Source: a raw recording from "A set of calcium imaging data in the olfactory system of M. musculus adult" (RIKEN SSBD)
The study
In vivo two-photon calcium imaging of the adult mouse olfactory system, from sensory neurons to mitral/tufted cells, comparing activity during nasal airflow and during odors at several dilutions.

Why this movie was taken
It is one trial of a concentration series in one mouse that also includes octylamine, other dilutions and blanks. The odor is 'Pna' (probably phenethylamine) at 1:8100, read from the file label. The mouse is tracheotomized, with artificial sniffing, one cycle per 0.6 s (inferred). GCaMP3 is in olfactory bulb mitral/tufted cells; that these are dendrites in glomeruli is inferred. Both panels show the same 509 x 24 µm strip (0.66 µm per pixel). Top: gray fluorescence, lightly smoothed. Bottom: dF/F against the mean of 48-53 s, blurred by 4 µm; black no change, red +30%, yellow +80%, white +150% or more, blue -25%, cyan -50%. 207 frames, 0.106 s apart, each the mean of 3 scans, cover 48.0-69.8 s of a 73 s recording. Stimulus times are not recorded; odor onset at about 55 s is inferred from sampled trials of the series. No motion or bleaching correction, so slow drifts or focus shifts may appear as signal.

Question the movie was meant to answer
Does mitral/tufted fluorescence change around the inferred time of this odor at this dilution, where along the strip, in which direction, and does it follow the sniff cycle?

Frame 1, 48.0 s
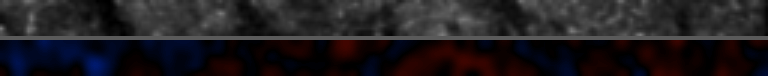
Mitral and tufted cells, the output neurons of the olfactory bulb, each send an apical dendrite into a glomerulus, where sensory axons expressing one receptor type converge and release glutamate. Depolarization admits calcium into the dendritic tuft, and GCaMP3 reports it as brighter fluorescence. Periglomerular and short-axon cells inhibit these tufts, so an odor can also lower their calcium. Because sensory neurons respond to airflow pressure as well as odor, each artificial sniff can drive the circuit by itself; GCaMP3 is slow enough to blunt a 0.6 s rhythm. This trial asks which tufts a dilute amine, probably phenethylamine, excites or suppresses beyond that airflow drive.

The strip crosses about five patches of fine-textured neuropil separated by darker gaps, probably neighbouring glomeruli, with their borders holding few labelled dendrites. The tufts are in their pre-odor state, seven seconds before the inferred onset: GCaMP3 sits modestly below its baseline mean in the first patch at the left end, and modestly above it in the fourth, with little deviation elsewhere. These offsets could be sniff phase, spontaneous activity, noise or a small tissue shift; one frame cannot separate them. The dark gap in the close-up stays near baseline.

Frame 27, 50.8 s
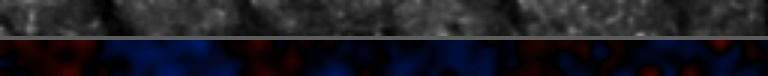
The tufts are still in their pre-odor state, but their calcium already pulses rhythmically. Averaged over each glomerulus, GCaMP3 peaks at 48.2, 48.7, 49.4, 49.9 and 50.5 s and dips between, so one pulse follows another at the inferred 0.6 s sniff interval. The second glomerulus-like patch swings most, from about 10% below to 10% above baseline. The fourth swings about two thirds as much, and the first, third and fifth about half. At 50.8 s the second and fourth are falling into the next trough, while the dark border left of the second patch barely changes, so the pulse follows dendrite-rich neuropil.

A shared, regular rise fits airflow-driven sensory input exciting several glomeruli at once, with unequal strength. The sniff itself is not recorded, so locking rests on the matching period. A rhythmic focus shift could also contribute, especially as the fall is fast for GCaMP3. The first and fourth patches' initial offsets were moments within this rhythm.

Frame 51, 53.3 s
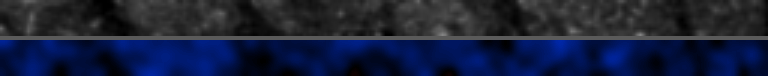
The tufts keep following the artificial sniff, well before the inferred odor onset. Calcium peaks in all five glomeruli at about 51.2, 51.8, 52.4 and 53.0 s, with troughs between and another now at 53.3 s, so no cycle is skipped. The interval is 0.60 s, equal to the inferred sniff period, which makes sniff-locking the most likely reading although airflow itself was not recorded.

The second glomerulus-like patch swings most, by about 9% either side of its mean, and the fourth by about 6%, so their sensory neurons may be more airflow-sensitive or their tufts less inhibited. The first, third and fifth swing by only about 4%, and the first peaks roughly 0.05 s after the second, so its input may arrive later. The present strip-wide dimming, 6-11% below baseline, is probably a trough between airflow-driven inputs, not odor suppression. Sideways tissue movement at the sniff rhythm is below about 0.1 µm, so it is unlikely to produce these swings, but rhythmic focus movement could contribute.

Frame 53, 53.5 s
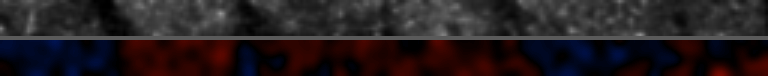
The tufts are probably receiving the next airflow-driven input: calcium climbs out of the trough within about 0.2 s, still before the inferred odor onset. The third glomerulus-like patch is already near baseline at 53.4 s, while the second is still slightly low. By 53.5 s GCaMP3 is modestly raised in the second, third and fourth patches, well under 30%. This high falls about one inferred 0.6 s cycle after the 52.9 s high and two after the one at 52.4 s, adding support for sniff-locking.

The recovery is uneven. The first patch and most of the fifth remain slightly below baseline, so their tufts may be more weakly or later driven. The change in the second patch stops near its dark borders, which favors dendritic calcium over a uniform brightness change, although a small focus shift could still contribute. The right end, past a narrow gap, rises while the fifth stays low, so it may be a separate glomerulus.

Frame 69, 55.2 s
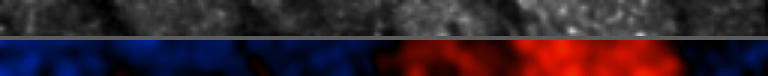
The fifth glomerulus's tufts have been abruptly excited, most likely by the first odor-laden sniff. They sit about 4% below baseline at 55.1 s, then GCaMP3 climbs to about 25% by 55.2 s, close to the inferred onset. The fourth rises less, to about 11%. So fast a rise suggests that the fifth's sensory neurons carry a receptor sensitive to this amine; a blank trial from this mouse shows no such jump there. In other work, the receptor TAAR4 detects phenethylamine at very low concentrations in mouse glomeruli [PMC6056506], but this glomerulus's receptor is unknown.

The rise fills the fifth patch and stops at the gap before the right end, supporting a separate glomerulus there. Its bright dendritic spots brighten in place, arguing against tissue movement.

Before this, the strip keeps alternating, low at 53.8-53.9 and 54.5 s and raised at 54.1 and 54.8 s, again one sniff cycle apart. The odor response starts out of the trough at 55.1 s, as the next sniff's input is due. The first three patches are modestly low, within a few percent of earlier troughs, so lateral inhibition is possible but unproven.

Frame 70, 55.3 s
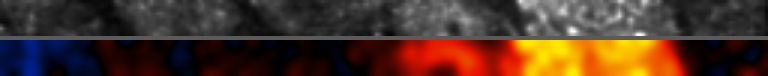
The fifth glomerulus's tufts are being driven hard: in about 0.1 s their GCaMP3 signal jumps from about 25% to roughly 65% above baseline, far beyond any pre-odor swing. Sensory axons are probably releasing a synchronized burst of glutamate, with tufted and mitral spikes and dendritic calcium channels amplifying it. GCaMP3 lags calcium, so the tufts' calcium may have risen even faster.

The fourth glomerulus rises in parallel to about 25%, and nearer 35% in its most active part. A dark pocket within it, perhaps a vessel or unlabelled cells, responds about half as much, which ties the signal to dendrites. In a blank trial from this mouse the fourth also brightens soon after this time, by tens of percent, so its response may be only partly due to this amine; a change in flow or leftover odor in the delivery line could add to it.

The second and third patches lift only to about 2% above baseline, short of the second's 8-10% at the two preceding sniff peaks, while the first stays slightly low. Weak lateral inhibition therefore remains possible. The right end barely changes, so excitation remains glomerulus-specific.

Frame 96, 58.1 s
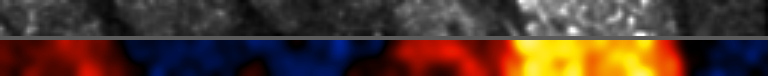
The fifth glomerulus builds to its strongest excitation within about 0.7 s of onset, and its tufts then follow the sniff with slowly shrinking peaks. GCaMP3 averages nearly 90% at 55.4 s and about 130% at 55.9 s, reaching 150% or more on the side facing the fourth glomerulus. Later sniff peaks fall to about 125%, 120% and 110%, with troughs at 56.3, 56.9, 57.5 and 58.1 s, the last near 70%. Calcium carried over between the first sniffs could explain the build-up; adaptation or growing inhibition could explain the decline. A blank trial from this mouse also excites this glomerulus, but later and to only about 35%, so most of this response depends on the odor.

The fourth cycles between about 15-25% and 45-50%. In the blank it peaks near 40%, so much of its response may not be specific to this amine.

The first glomerulus joins late, from about 56.5 s. It peaks near 20% and falls below 10% between sniffs, about 0.1 s after the second. It does not do this in the blank and responds more to stronger dilutions, favoring a genuine odor response over a focus shift. The second's sniff peaks grow to 15-20%. The third never exceeds about 2%, although it rises in the blank, so weak inhibition remains likely.

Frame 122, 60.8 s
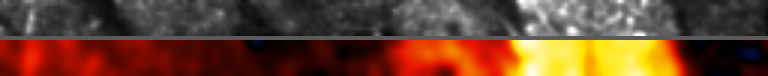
The fifth glomerulus's tufts stay strongly excited while each sniff modulates them, so the fall at 58.1 s was a sniff trough, not the odor response ending. GCaMP3 peaks at 58.4, 59.0, 59.5, 60.2 and 60.8 s and falls to about 60-70% in between. Each sniff probably renews glutamate release before calcium and the indicator recover. The peaks decline from about 105% to 93% and the troughs from about 70% to 60%, so the tufts adapt slowly or gather inhibition as the odor continues.

The fourth glomerulus keeps the same beat, between about 15% and 45%. The second alternates between 15-20% above baseline and a few percent below it. Its average is now about 8% above baseline, against zero before odor, so it carries a small extra excitation besides airflow drive.

The first is low at 59.4 s while the fifth is rising toward its peak, and high at 60.3-60.4 s while the fifth is falling. It trails the second by about 0.12 s in this interval, against about 0.05 s before odor, so its input or spiking comes later in the sniff. One process there exceeds 30%, perhaps an active dendrite.

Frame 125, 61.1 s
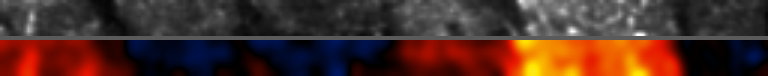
The tufts are in the falling phase of one sniff, followed through consecutive frames. Between inputs, glutamate release probably wanes, inhibition from periglomerular cells may help, and calcium is cleared from the dendrites. The fifth glomerulus drops from about 93% at 60.8 s to 80%, 65% and then 50% by 61.1 s. The fourth falls from about 37% to 14%, a larger proportional loss, as expected if more of its signal depends on each sniff's input. This low comes one cycle after the one at 60.5 s, but in the fifth it is the deepest since the odor response built up, beyond the slow decline of earlier troughs. Its odor input may already be weakening.

The second and third slip from slightly above to slightly below baseline. Because that baseline averages over sniffs, this is probably an ordinary trough, not odor suppression.

The first moves later: it strengthens slightly at 60.9 s and still holds about 20% while its neighbours fall. This matches the lag of about 0.1 s it has kept since joining and argues against one uniform focus shift, though uneven tissue movement remains possible.

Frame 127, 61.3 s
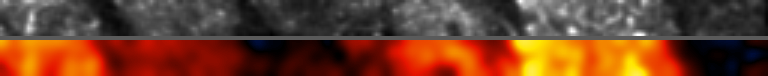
The next sniff is re-exciting the tufts within about 0.2 s, but the fifth glomerulus answers it weakly. It rises only from about 50% to 60%, against 93% at the previous sniff peak, so its odor drive is probably beginning to fail. The fourth climbs from about 14% to 39%, close to its recent peaks, with its dark pocket again lagging. The upswing comes about one cycle after the 60.8 s peak.

The second glomerulus goes from slightly below baseline to nearly 20% above and the third to about 6%, so their lows were troughs, not lasting inhibition.

The first jumps from about 20% to 47%, roughly double its earlier sniff peaks, and is still climbing. Its surge comes just as the fifth weakens, so relief from inhibition or a change of airflow as the odor is switched off could drive it; so could growing recruitment by the odor. The same surge at this time in two trials with stronger odor from this mouse makes a chance focus shift unlikely. The increase fills the patch while its bright process stays in place. The right end stays near baseline, so recruitment remains selective.

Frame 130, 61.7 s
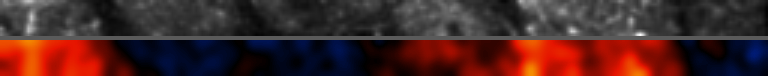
The sniff-driven tufts complete another cycle, and the fifth glomerulus's odor drive is probably waning. Its GCaMP3 signal falls from about 60% at 61.3 s to 25% by 61.7 s, one cycle after the 61.1 s low of 50%, and the peak between them was a third lower than the one before. Both fall well outside the slow decline of earlier sniffs. Odor clearing from the airway, sensory adaptation or growing inhibition could each cause this; the odor's end is not recorded.

The fourth glomerulus drops in parallel from about 39% to 12%. The second and third slip just below baseline, as in earlier airflow troughs, so this is not clear odor suppression.

The first glomerulus peaks at about 50% at 61.4 s, one frame after its neighbours, then falls to about 33% by 61.7 s. It keeps the later sniff phase seen earlier and retains proportionally more of its signal, so its tufts lose calcium or excitation more slowly or receive later input.

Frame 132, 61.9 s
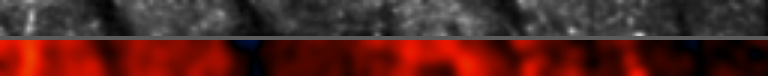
The fifth glomerulus has probably lost its odor drive: its tufts keep dimming while the next sniff re-excites their neighbours. GCaMP3 there falls from about 25% to 10% over 0.2 s, with only a few bright dendritic spots and the edge facing the fourth glomerulus staying higher. At 61.3 s, one inferred cycle earlier, this glomerulus was rising. Without fresh odor-evoked glutamate release, calcium clearance would dominate; late inhibition or adaptation could add to the fall, which is quick for GCaMP3.

The second glomerulus climbs from below baseline to nearly 20% above, the third to about 10%, and the fourth to about 25%, again around its dark pocket. Airflow therefore still drives these tufts. Before odor the fifth pulsed in step with them, at about half the second's size, so its missing upswing is a real loss and not just a glomerulus insensitive to airflow. Opposite changes in adjacent glomeruli also argue against a uniform focus shift.

The first glomerulus eases only slightly, to about 25%, consistent with its slower decay.

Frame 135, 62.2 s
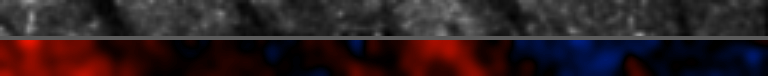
The fifth glomerulus's tufts have gone from strong excitation to just below their pre-odor calcium within about 1 s, supporting the loss of odor drive. GCaMP3 there reaches baseline at about 62.1 s, while the second and fourth glomeruli are still raised by the sniff, and is only about 4% below it by 62.2 s, with one dendritic spot still slightly raised. It shows no upswing in this cycle. The dip is still within its pre-odor troughs, so it may be no more than a sniff trough; periglomerular inhibition outlasting the odor, adapted sensory neurons or an after-hyperpolarization could also be starting to pull it down.

The other glomeruli are falling toward a trough about one cycle after 61.7 s. The second peaks near 20% at 62.0 s, then drops through 13% to about 2% in two frames, with the third close behind. The fourth peaks near 28% at 62.0 s and falls to about 11%. The first still retains about 15%, again its slower decay.

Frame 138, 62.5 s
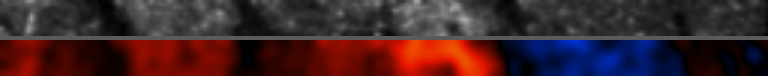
The fifth glomerulus's tufts are now probably suppressed rather than merely missing their odor drive. GCaMP3 there sinks from about 7% below baseline at 62.3 s to 10% below at 62.5 s, past its deepest pre-odor trough, while a new sniff re-excites its neighbours. Falling through this upswing makes an ordinary trough unlikely, and the right end's return to near or just above baseline weakens uniform drift. Lasting periglomerular inhibition, an after-hyperpolarization or adapted sensory neurons remain possible. In other work, mitral and tufted calcium suppression usually went with reduced glutamate input to the same glomerulus [PMC8059884], which favors reduced input, but this movie cannot choose among them.

The second, third and fourth glomeruli bottom out at 62.3 s, one inferred cycle after 61.7 s, then climb within 0.2 s. The second reaches about 16% and the third about 12%. The fourth jumps from about 7% to 32% around its dark pocket, above its last peak and its pre-odor swings. Its tufts may be gaining from less inhibition by the silenced fifth, or from residual odor.

The first eases to about 10%, higher along its bright process, and shows little upswing, so its late response is fading.

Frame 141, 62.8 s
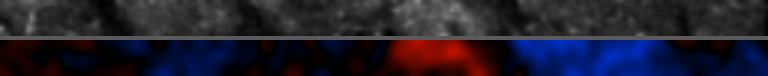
The sniff-driven tufts are falling into their next trough, while the fifth glomerulus keeps sinking with almost no rhythm of its own. The second glomerulus's GCaMP3 falls steadily from about 16% above baseline to about 5% below it by 62.8 s, and the third returns to baseline, roughly one inferred cycle after the 62.3 s low. Glutamate release probably wanes between sniffs while calcium is cleared.

The fifth moves smoothly from about 10% to 13% below baseline through both upswing and trough, so its low calcium is not a sniff phase. Before odor it pulsed with every sniff. Its tufts may be held near a calcium floor by inhibition, or its sensory neurons may be adapted and deaf to airflow too. The right end also slips slightly low, leaving a little drift possible.

The fourth declines from about 33% to 14%, still above its 62.3 s trough of about 7%. Its excitation therefore outlasts one strong sniff, consistent with residual odor or reduced inhibition. The first returns to near baseline, its late response now essentially over.

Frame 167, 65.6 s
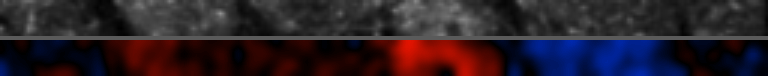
The fifth glomerulus's tufts stay suppressed for more than 3 s after losing odor drive, while airflow keeps re-exciting their neighbours. GCaMP3 there sinks to about 16% below baseline at 64.0-64.6 s and eases to about 11% below by 65.6 s. Its sniff swings shrink to about a third of their pre-odor size. A brief after-hyperpolarization seems too short to explain this; lasting inhibition or desensitized sensory neurons that respond less to both odor and airflow fit better. The right end stays much nearer baseline, and dendritic spots remain in place, so general drift is unlikely to explain it.

The second and third glomeruli peak at about 63.1, 63.8, 64.3, 64.9 and 65.5 s, with troughs between, so they follow each 0.6 s cycle. The fourth's peaks decline from about 31% to 18% and its troughs from about 10% to 2%: its extra excitation is fading on top of airflow drive.

The first glomerulus rises only about 5-7% in the first two highs and stays near or below baseline afterward, so its late response is over.

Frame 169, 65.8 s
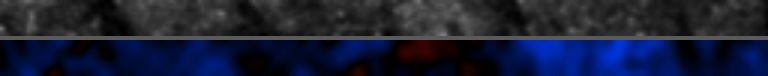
The tufts are dropping into another sniff trough, and the fourth glomerulus returns to its pre-odor average. Its GCaMP3 falls from about 18% above baseline to 2% by 65.8 s, the same level as its last trough at 65.3 s. Its floor has therefore stopped falling at roughly baseline. Because its pre-odor troughs dipped 5-9% below baseline, a small residual odor input or disinhibition probably still holds it up.

The second glomerulus slips from about 6% above to 7% below baseline and the third to about 4% below. Calcium clearance between glutamate pulses probably explains this.

The fifth goes from about 11% to 14% below baseline, so suppression continues and the slight easing at 65.6 s was a sniff high. This small dip could be weak airflow modulation still reaching its tufts. The first glomerulus and right end sink modestly too, however, so a small focus movement may add to this strip-wide fall, as at 53.3 s.

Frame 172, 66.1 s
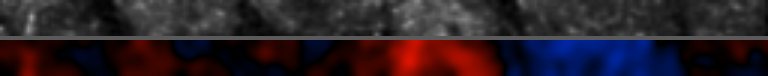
The next airflow-driven input is probably re-exciting the tufts, as the strip climbs out of its trough within about 0.2 s. GCaMP3 is still low at 65.9 s, six inferred cycles after the 62.3 s low, and then rises, so the sniff rhythm keeps running well after odor drive ended. The fourth glomerulus gains most, going from about 2% to 18% above baseline and weaker around its dark pocket. This equals its 65.6 s peak and exceeds its pre-odor peaks of about 10%, so some residual drive or disinhibition probably persists.

The second and third glomeruli recover only patchily, to about 3%, and the first rises mainly along its bright process. The fifth eases from about 14% to 10% below baseline, but never reaches it. Its tufts may feel some airflow, yet stay suppressed. The strip-wide recovery leaves a small focus contribution possible.

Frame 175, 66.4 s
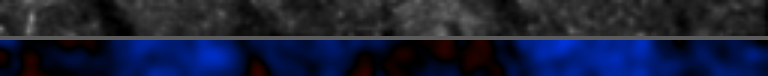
The tufts are sliding into the next sniff trough, about one inferred cycle after the low at 65.8-65.9 s, as glutamate release probably wanes and dendritic calcium is cleared. GCaMP3 in the fourth glomerulus falls steadily from about 18% above baseline to 1% by 66.4 s, nearly the same floor as in its last two troughs. Its pre-odor troughs went 5-9% below the sniff-averaged baseline, so a small excess of excitation remains.

The second glomerulus drops from about 3% above to 12% below baseline, as deep as its pre-odor troughs. Its right part is a few percent lower than its left throughout, a difference in level and not a lead in time. The first keeps only a faint rise along its bright process.

The fifth returns to about 14% below baseline, now nearly matched by the second. Depth alone no longer singles it out; its failure to recover during sniff highs does. The right end also dims, so focus movement or bleaching may slightly deepen this trough.

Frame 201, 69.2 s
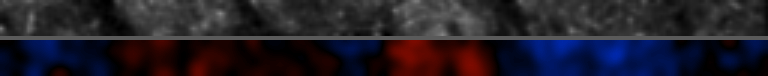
The tufts have largely settled back to airflow-driven rhythm, except in the fifth glomerulus, where suppression has now outlasted the odor drive by about 7 s. GCaMP3 there stays roughly 9-14% below baseline, easing slightly at each sniff high, including 69.2 s; its swings are still less than half their pre-odor size. Such persistence favors lasting inhibition or desensitized sensory neurons. The right end and first glomerulus now average about 4% low, so slow drift or bleaching may account for a few percent, but not all.

The fourth glomerulus peaks at 66.7, 67.3, 67.9, 68.5 and 69.1 s, one sniff apart, with troughs slightly below baseline. Its peaks shrink from about 15% to 10%, so the excess left after odor is still fading slowly, while airflow keeps driving it.

The second swings from about 10-13% below baseline to 3-8% above, close to its pre-odor range, so airflow drive there is unchanged. The first dips below baseline in every trough and barely reaches it at the highs, perhaps from weaker drive or a small focus shift.

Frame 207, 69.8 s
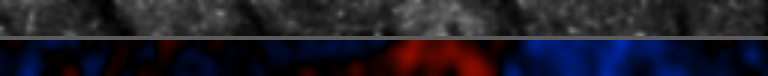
The tufts complete one more sniff cycle, with airflow still driving them while the fifth glomerulus stays suppressed to the end. GCaMP3 in the fourth falls from about 10% above baseline to 4% below it by 69.4-69.5 s, then climbs to about 14% by 69.7 s. Both its floor and its peak sit a few percent above their pre-odor values, and its swings are somewhat larger, perhaps through increased airflow gain, reduced inhibition or a trace of odor.

The second swings from about 4% above baseline to 11% below and back, in step with the fourth. The first and third follow weakly. The fifth sinks to about 13% below baseline and recovers only to 9% below, so weak airflow drive probably rides on lasting suppression. The strip-wide trough leaves some focus movement possible.

Overall, this odor most likely excited the fifth glomerulus strongly and the first weakly and late, with sniff modulation, then left the fifth suppressed. The fourth was excited too, but a blank trial from this mouse excites it by more than half as much, so its response is only partly attributable to the odor.

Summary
Mitral and tufted cell tufts collect glutamate from sensory axons in each glomerulus, while local interneurons inhibit them; GCaMP3 reports the resulting calcium. Before odor (48.0-55.1 s), all five glomeruli pulsed together every 0.60 s, by about 9% either side of baseline in the second, 6% in the fourth and 4% in the others, probably driven by airflow at each artificial sniff. At 55.2-55.3 s the fifth glomerulus was abruptly excited, reaching about 65%, while the fourth reached about 25%. The fifth peaked near 130% at 55.9 s, as calcium and indicator signal probably carried over between sniffs; its sniff peaks then declined to 93% at 60.8 s. The first joined late, from about 56.5 s, always about 0.1 s behind its neighbours in the sniff, and surged to about 50% at 61.4 s as the fifth weakened. From 61.1 to 62.2 s the fifth lost its excitation, probably because odor input ended, then sank to about 16% below baseline by 64 s. It stayed 9-16% low until 69.8 s, with its sniff pulses shrunken, perhaps through lasting inhibition or desensitized sensory neurons, while the second and fourth kept cycling and the first faded.

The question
Yes: fluorescence changes at the inferred odor time, selectively. It rises strongly in the fifth glomerulus and moderately in the fourth (55.2-55.3 s), and later in the first (56.5-62.5 s). The second gains only about 8% on average and the third nothing clear; the right end changes little. The fifth then reverses to a lasting decrease (62.3-69.8 s). The rhythm matches the inferred sniff cycle through nearly every cycle before, during and after odor, so sniff-following is very likely, though the sniff itself is unrecorded. A blank trial from the same mouse is not silent: at this time it shows about 20% in the fourth, up to 35% in the fifth after a delay, and a small undershoot. The fifth's fast, large rise and the first's late one exceed the blank, so they are probably odor responses; much of the fourth's may not be.

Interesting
1. The fifth glomerulus responds most strongly, then stays suppressed for over 7 s, and its sniff pulses fall to about a third of their pre-odor size before partly returning. Its tufts may be inhibited, or its sensory neurons desensitized. The undershoot is fairly certain, since smaller ones recur in the blank and at 1:300, but its cause is not; drift may add a few percent. Image sensory-axon calcium or glutamate there, and block GABA receptors locally.

2. The fourth glomerulus responds in the blank as well, and its sustained response is smaller at stronger dilutions (about 30% here, 12% at 1:300, near zero at 1:100). A flow change or leftover odor may excite it, and stronger odor may inhibit it through other glomeruli. Confidence is moderate, from one trial each. Measure odor and flow at the nose, repeat blanks, and silence the fifth reversibly.

3. The first glomerulus responds late, trails in sniff phase, and surges as the fifth loses its drive. It lacks the sustained response in the blank and grows at 1:300 and 1:100, so a focus shift is unlikely. It could reflect weak receptor input, polysynaptic recruitment or, for the surge, disinhibition or a valve-related flow change. Confidence is moderate. Vary odor duration to see whether the surge follows the odor's end, and measure latency across dilutions.

